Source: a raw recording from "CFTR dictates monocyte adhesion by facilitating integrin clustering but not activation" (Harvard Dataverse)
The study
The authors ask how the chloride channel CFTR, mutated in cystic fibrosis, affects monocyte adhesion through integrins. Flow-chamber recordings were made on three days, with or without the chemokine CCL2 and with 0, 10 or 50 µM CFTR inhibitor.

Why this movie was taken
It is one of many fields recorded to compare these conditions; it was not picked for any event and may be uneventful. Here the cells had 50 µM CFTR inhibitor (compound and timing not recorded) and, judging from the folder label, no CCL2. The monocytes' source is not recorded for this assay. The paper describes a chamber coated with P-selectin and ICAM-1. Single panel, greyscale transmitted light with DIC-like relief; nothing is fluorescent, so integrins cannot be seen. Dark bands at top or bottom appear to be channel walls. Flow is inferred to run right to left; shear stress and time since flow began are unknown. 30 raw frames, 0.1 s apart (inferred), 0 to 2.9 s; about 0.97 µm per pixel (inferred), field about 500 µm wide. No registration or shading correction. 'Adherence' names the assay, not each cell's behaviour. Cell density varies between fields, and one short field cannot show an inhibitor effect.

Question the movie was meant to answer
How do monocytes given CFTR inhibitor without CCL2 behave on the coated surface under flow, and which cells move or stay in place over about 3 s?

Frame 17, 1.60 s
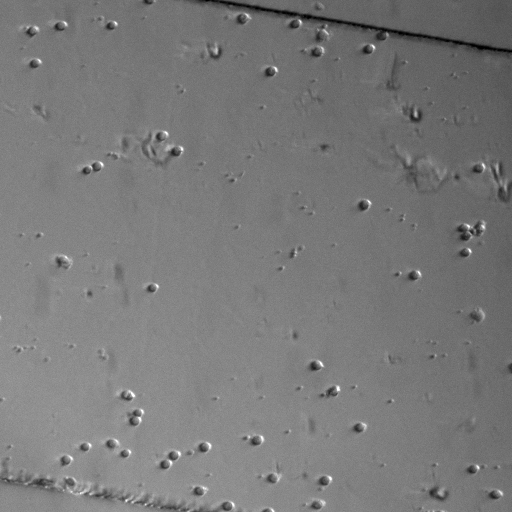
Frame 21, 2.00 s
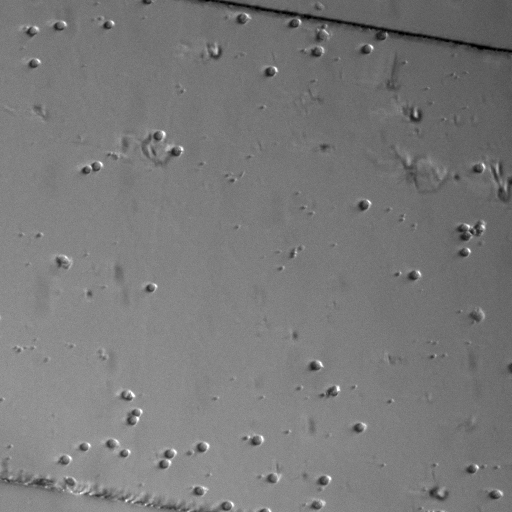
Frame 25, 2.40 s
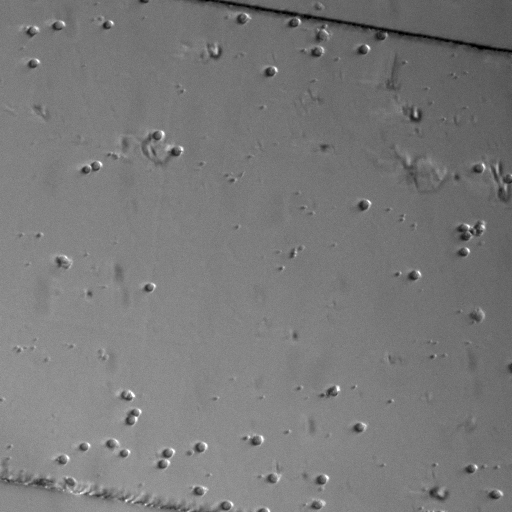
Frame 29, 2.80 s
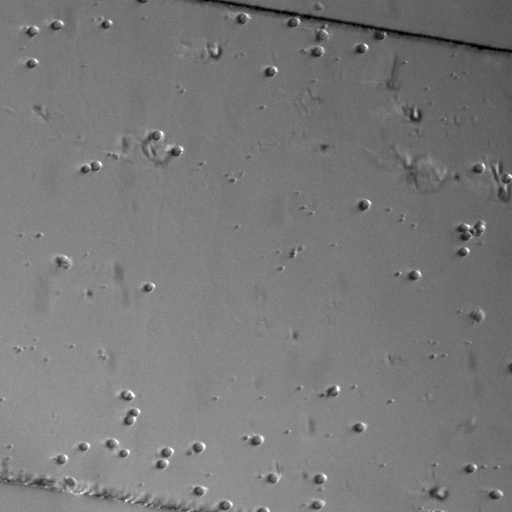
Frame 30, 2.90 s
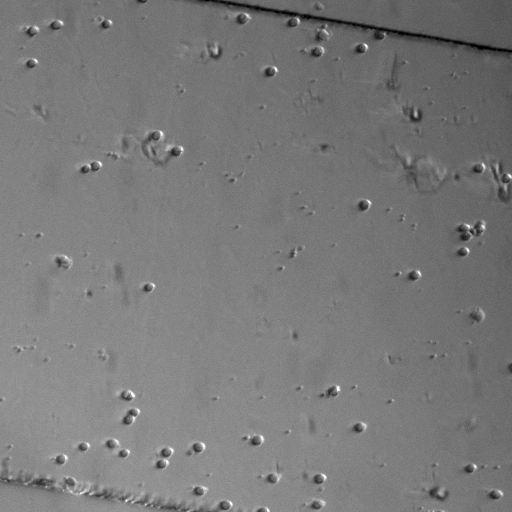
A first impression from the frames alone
The freed cell can serve as an internal gauge of the unrecorded shear. The notes measured the released cell at about 2 mm/s. Shear is not recorded, but a sphere 10–13 µm across moving freely close to a wall travels at a speed set by the local shear rate and its radius. Taking a radius of about 5–6 µm and a near-wall slowing factor somewhat below one, the inferred shear rate is several hundred per second, or a wall shear stress of several dyn/cm² in an aqueous medium. This makes 1–6 µm/s travel strongly braked. It depends on the inferred pixel size and frame interval, on one cell, and on the cell staying near the surface; lifting away would make the shear look too high.

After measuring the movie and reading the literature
A freed cell only roughly gauges the flow
One white blood cell that let go of the coated surface was swept off at about 2 mm per second or more, several hundred times faster than its slowly moving neighbours, but its height and exact later speed are unknown, so it shows the strength of the flow only to within a factor of two or three.

First, what failed or could not be tested. The source paper could not be opened, so the estimate was never checked against a recorded shear stress. The cell's height is unknown. My earlier reading that released cells speed up holds for only 1 of 2 releases seen: in the second, in a field without inhibitor, streak contrast is level along its length. Passing cells also fade between frames in 5 of 7 series, by 11-26%, one while keeping the same streak length.

What is seen is solid. Most objects here stay put; 19 creep downstream at 1.5-6.6 µm/s. One isolated cell shifts about two pixels, lets go during the frame-24 exposure and is gone in frame 25. Frame 24 holds a half-strength image of it and a two-toned streak pointing downstream; frame 25 holds the next piece, reaching the field edge. The signal lost from the cell's place reappears along the streak, 0.96-0.98 in total, and nothing lies upstream, so this is the same cell. The two pieces join, so the exposure nearly fills the frame interval.

The first reader's 2 mm/s is right as an average: about 130 pixels in half to six tenths of a frame, 2.1-2.5 mm/s at the inferred scale. Read as time spent per pixel, fading contrast would raise the later speed to 3.5 mm/s; allowing the contrast loss found in a passing cell of the same movie gives about 2.6. Acceleration is about 55% likely, and its cause is untested.

Sphere-near-wall theory converts these speeds to roughly 260-1490 per second depending on speed and gap, and 540-650 for the first reader's assumptions. 'Several hundred per second, several dyn/cm²' is fair as an order of magnitude, no better. That the 19 movers are strongly held needs no shear value: the freed cell outran them at least 280-fold.

Could processing have made it? Frames are raw single exposures, not projections; motion blur makes the streak, which is how speed is read. Averaged frames served only as background and cell template. Compression in the AVI is unknown. The streak is visible in an unprocessed frame, but contrast-based speed could be distorted by focus.

The behaviour is ordinary. All 5 other movies opened show free cells as streaks, complete ones 182-321 pixels per frame and one over 400. The second release covered at least 170 pixels in the remaining 0.6 frame or less. Nothing bears on CFTR. The nearest paper opened, PMC8230032, already sets out the wall hydrodynamics; what remains is a rough number for this setup.

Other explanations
1. Another cell passing: rejected (<3%). The streak starts at the cell, its signal matches what the cell's place lost, and none lies upstream.

2. The streak fades from contrast loss, not acceleration: about 45%. For: 5 of 7 passing-cell series fade by 11-26%, one at constant streak length; the second release shows no decline away from the cell (2.4, 2.7, 2.6, 2.3 by 40 px bins); frame geometry alone does not require acceleration. Against: lobe spacing stays 7 px; frame-24 signal closes; the fall beyond the unsafe first bin, about 35%, exceeds the passing-cell range.

3. True acceleration: about 55%, by rising off the wall or by residual tethers. Neither can be seen, and I do not choose between them. Near contact to half a radius up alone would allow about threefold.

4. Wrong time or pixel scale: all mm/s and shear values scale with it; not testable here. Ratios are unaffected.

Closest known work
Nearest: PMC8230032 (passages read): Goldman's force and torque on a wall-bound cell and jumps when tethers break; it lists Pickard & Ley 2009, micro-PTV of shear on adherent leukocytes (title only, not opened). Same: near-wall hydrodynamics of leukocytes. Differs: not a released cell's blur streak. Left as new: only the reading for this one unrecorded setup.

PMC2787012 (passages read): simulated sphere speed near a wall against Goldman's tables, depending on gap; shear known (50 /s).

PMC5663538 (passages read): free-flowing cells separated from rolling ones by velocity cut-offs 125, 250, 375 µm/s at 0.5, 1.0, 1.5 dyn/cm²; shear known.

PMC4928115 (passages read): rolling neutrophils jump at tether break; rolling 5.2 µm/s at 6-10 dyn/cm², similar to the movers here; the cells stayed bound.

PMC10164934 (passages read): free, rolling and firm HL60 cells counted on P-selectin with or without ICAM-1; no gauge.

PMC4474963 (passages read): simulation only.

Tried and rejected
- Correction to my first version: the second release is in the no-inhibitor field (NA field 4), not the 10 µM field. I had also cited only two passing-cell series, the steadier ones; 5 of 7 fade.
- Acceleration as an established result: withdrawn to about 55%. It rests on contrast, and the second release does not show it.
- Passing cells as a clean gauge: complete streaks 182-321 px/frame, one over 400. Some slower ones are near side walls and heights are unknown.
- Comparing shear between conditions: too few cells.
- Other2 frame 6 streak and the dark object in other2 frames 3-4: identity unclear.
- Not run: recorded flow settings (source not open), height (no z data), a signal balance for the second release (tool calls used up).

